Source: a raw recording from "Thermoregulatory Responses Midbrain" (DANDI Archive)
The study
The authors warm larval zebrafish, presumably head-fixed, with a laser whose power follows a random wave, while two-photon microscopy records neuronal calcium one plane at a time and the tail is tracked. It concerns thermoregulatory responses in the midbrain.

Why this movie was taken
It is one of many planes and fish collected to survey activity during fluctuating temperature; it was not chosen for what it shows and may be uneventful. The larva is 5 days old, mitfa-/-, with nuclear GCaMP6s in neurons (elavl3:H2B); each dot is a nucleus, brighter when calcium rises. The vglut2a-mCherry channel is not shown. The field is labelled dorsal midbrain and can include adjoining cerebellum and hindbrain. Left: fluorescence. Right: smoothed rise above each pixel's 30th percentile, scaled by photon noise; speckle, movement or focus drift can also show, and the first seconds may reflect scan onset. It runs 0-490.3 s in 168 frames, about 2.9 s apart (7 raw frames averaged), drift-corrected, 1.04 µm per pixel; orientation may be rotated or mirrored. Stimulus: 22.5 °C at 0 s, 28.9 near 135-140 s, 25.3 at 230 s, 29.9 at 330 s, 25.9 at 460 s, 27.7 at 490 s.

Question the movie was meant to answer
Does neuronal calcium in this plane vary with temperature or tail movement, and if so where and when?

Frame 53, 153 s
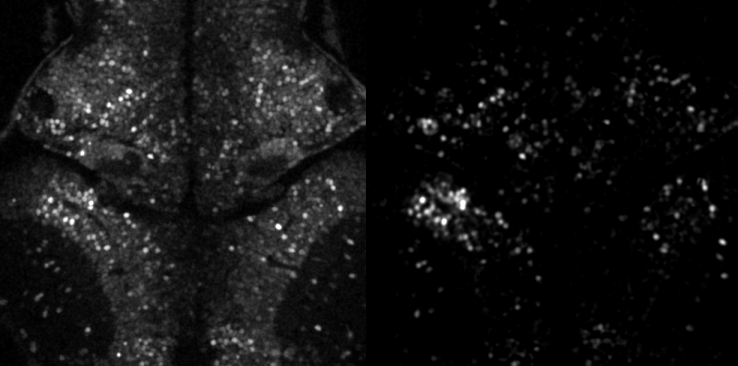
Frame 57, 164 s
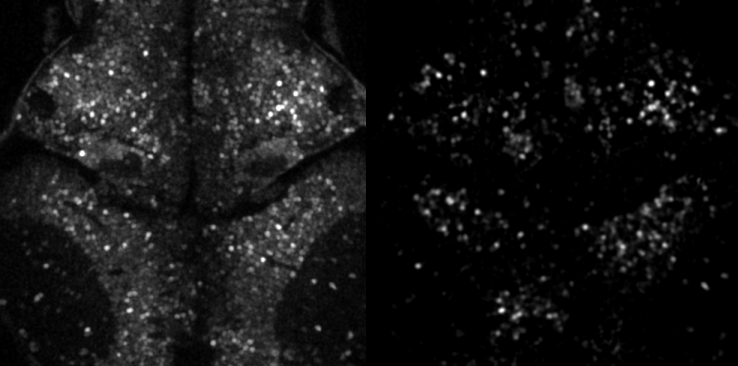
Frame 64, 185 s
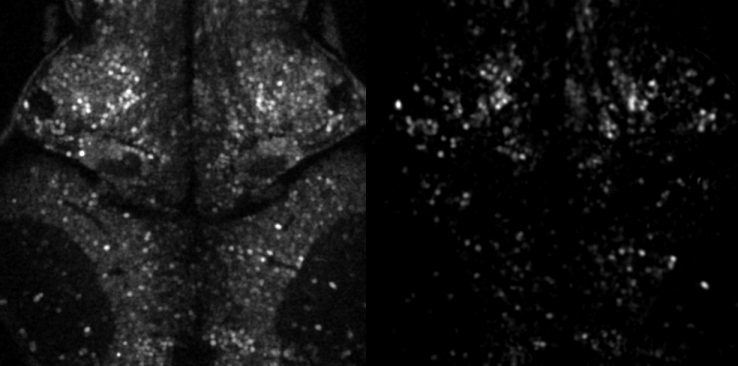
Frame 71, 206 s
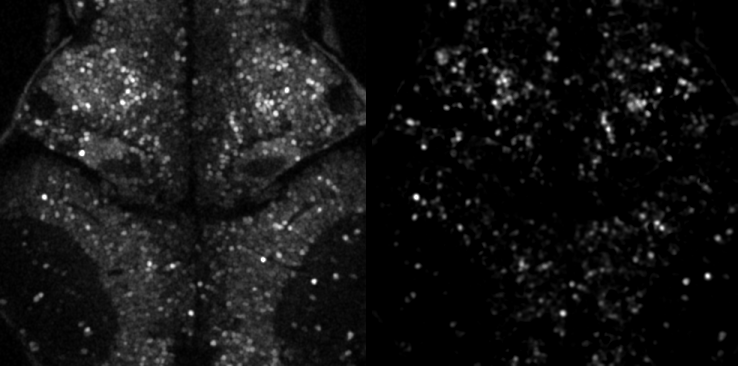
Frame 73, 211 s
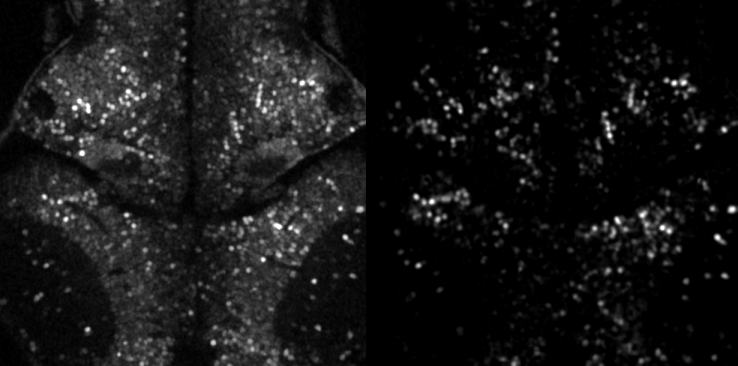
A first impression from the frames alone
Posterior tectal assemblies burst mostly while the water cools. Seen: dense posterior bursts at 153-161, 208-214, 349-355 and 382-385 s, with smaller ones near 276 and 299 s. From the notes, all fall when the water is cooler than 10 s before, and only the 73 s burst does not. Also from the notes, partial correlations of about -0.43 and -0.45 remain after allowing for depth and tail movement. A cooling-linked signal in a mainly visual area would be notable. Inference: it could be a cooling input, arousal after relief from heat, or slow spontaneous bursting that happened to align with a few cooling phases.

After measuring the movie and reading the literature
Fish visual-brain bursts timed to cooling, one movie
In one recording from one young zebrafish, 9 to 10 of 11 bursts of nerve-cell activity at the back of the main visual brain area came while the water was cooling (about 5 expected by chance); of three other fish filmed in similar places, one showed this more weakly, one showed nothing and one leaned the other way.

Needed tests that cannot be run come first: other planes of this fish, eye position, a laser-light control and repeated cooling steps are unavailable. One that could be run, repetition in other fish, mostly went against a general claim: 1 of 3 dorsal fish repeats it.

At the bottom of the field lies the optic tectum (anatomy inferred). In the caudal part of its cell layer, compact groups of nuclei brighten severalfold and fall silent again, sometimes left first, sometimes both sides together. These bursts are seen in the raw fluorescence as well as in the rise panel.

Their timing in this movie favours cooling. Of 11 merged events, 9 to 10 fall while temperature is dropping, about 5 expected (p = 0.013-0.025). Cooling troughs carry a peak 11 of 11 times and warming peaks 3 of 11; chance alone would give 7.7 troughs, so the contrast (p = 0.006) matters more than the count. Correlation with the 10-s temperature change is -0.58 on each side, beyond phase-randomised and wrong-fish nulls, present in both halves and after adjustment for tail, temperature and diffuse neuropil signal. With the four largest events left out, 6 of 8 remain in cooling (p = 0.09), so power is limited.

Regional specificity is incomplete. Cerebellar boxes and a midline rostral box are near zero, but the right neuropil box is as negative as the tectum (-0.65) and right strips stay negative farther rostrally. Ventral fish also show broad negative correlations.

Fish 8 repeats it more weakly (11 of 13 events, p = 0.006; trough test p = 0.05). Fish 3 shows nothing (6 of 11), and fish 36 leans to warming (3 of 11, r = +0.41).

Could processing have made it? Averaging seven frames and smoothing blur onset by about 3 s but cannot create lateralised bursts. Drift is at most 0.1 px. The excerpt is a single 490-s plane with few events; chance alignment therefore remains the main statistical rival. Temperature is modelled from laser output.

Mechanism is untested. Spontaneous tectal assemblies of this form are known (PMC6021757); cooling may raise their probability directly, through arousal or eye movement, or through a visual response to falling laser light. The source paper, PMC10310322, reports cooling and cold-responsive neuron classes, including cold-excited midbrain cells. What is left as new is only the cooling-timed caudal tectal bursting in this movie and, more weakly, in one other; it was not found in the passages read.

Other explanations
1. Spontaneous assemblies aligned by chance. For: only 11 events in the main movie, 2 of 3 other dorsal fish show bursts with no cooling preference, 6 of 8 smaller events gives p = 0.09. Against: checks and fish 8. About 15-20% for this movie.
2. Arousal, eye movement or motor state triggered by cooling. For: tail versus dT r = -0.35; tail versus left tectum 0.48, right 0.17. Against: partial r -0.59; holds in low-tail (-0.47) and high-tail (-0.71) frames. Tail data are 10-s means; no eye tracking in the data given. About 25% as the route; untested.
3. Visual OFF response to falling stimulus-laser light. Untested; the passages read do not say whether the fish could see the laser. About 15%.
4. Thermal dimming, focus, drift. Dim neuropil pixels change +0.33 %/C left and -1.1 %/C right, so a small right-sided diffuse component exists, but several-fold nuclear brightening and r -0.50 to -0.54 after removing it argue against. Under 5% for the bursts.
5. Temperature is modelled from laser output, not measured at the fish, so lag is uncertain.

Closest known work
Nearest: PMC10310322 (opened in parts). Same dataset; cooling-rate and cold-excited single-neuron classes, some cold-excited ones in midbrain. Left as new: timing of whole caudal tectal bursts to cooling, in one movie and more weakly in a second, not described in the passages read.
PMC6021757 (opened in parts): spontaneous compact tectal assemblies that persist without retinal input. Same burst form; no temperature passage found.
PMC7390641 (opened in parts): tectal responses to a moving dot at different stable temperatures; not bursts timed to cooling.
Haesemeyer et al. 2018 (cited by the source) was not opened: two guessed ids were not in the collection, so overlap is untested.

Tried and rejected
Drift, focus, saturation: do not explain the bursts. Absolute temperature as driver (r 0.14). Tail movement as sole cause, at 10-s resolution only. ROI placement: 50 jittered left boxes give -0.52 to -0.62; right not jittered. Right-panel processing: raw left-panel fluorescence agrees. Universal tectal cooling response: rejected by fish 36 and fish 3. My first draft's bare "11 of 11 troughs" overstated the case, since 7.7 are expected by chance.
Not runnable: neighbouring planes, eye position, dark or laser-light control, controlled cooling steps.

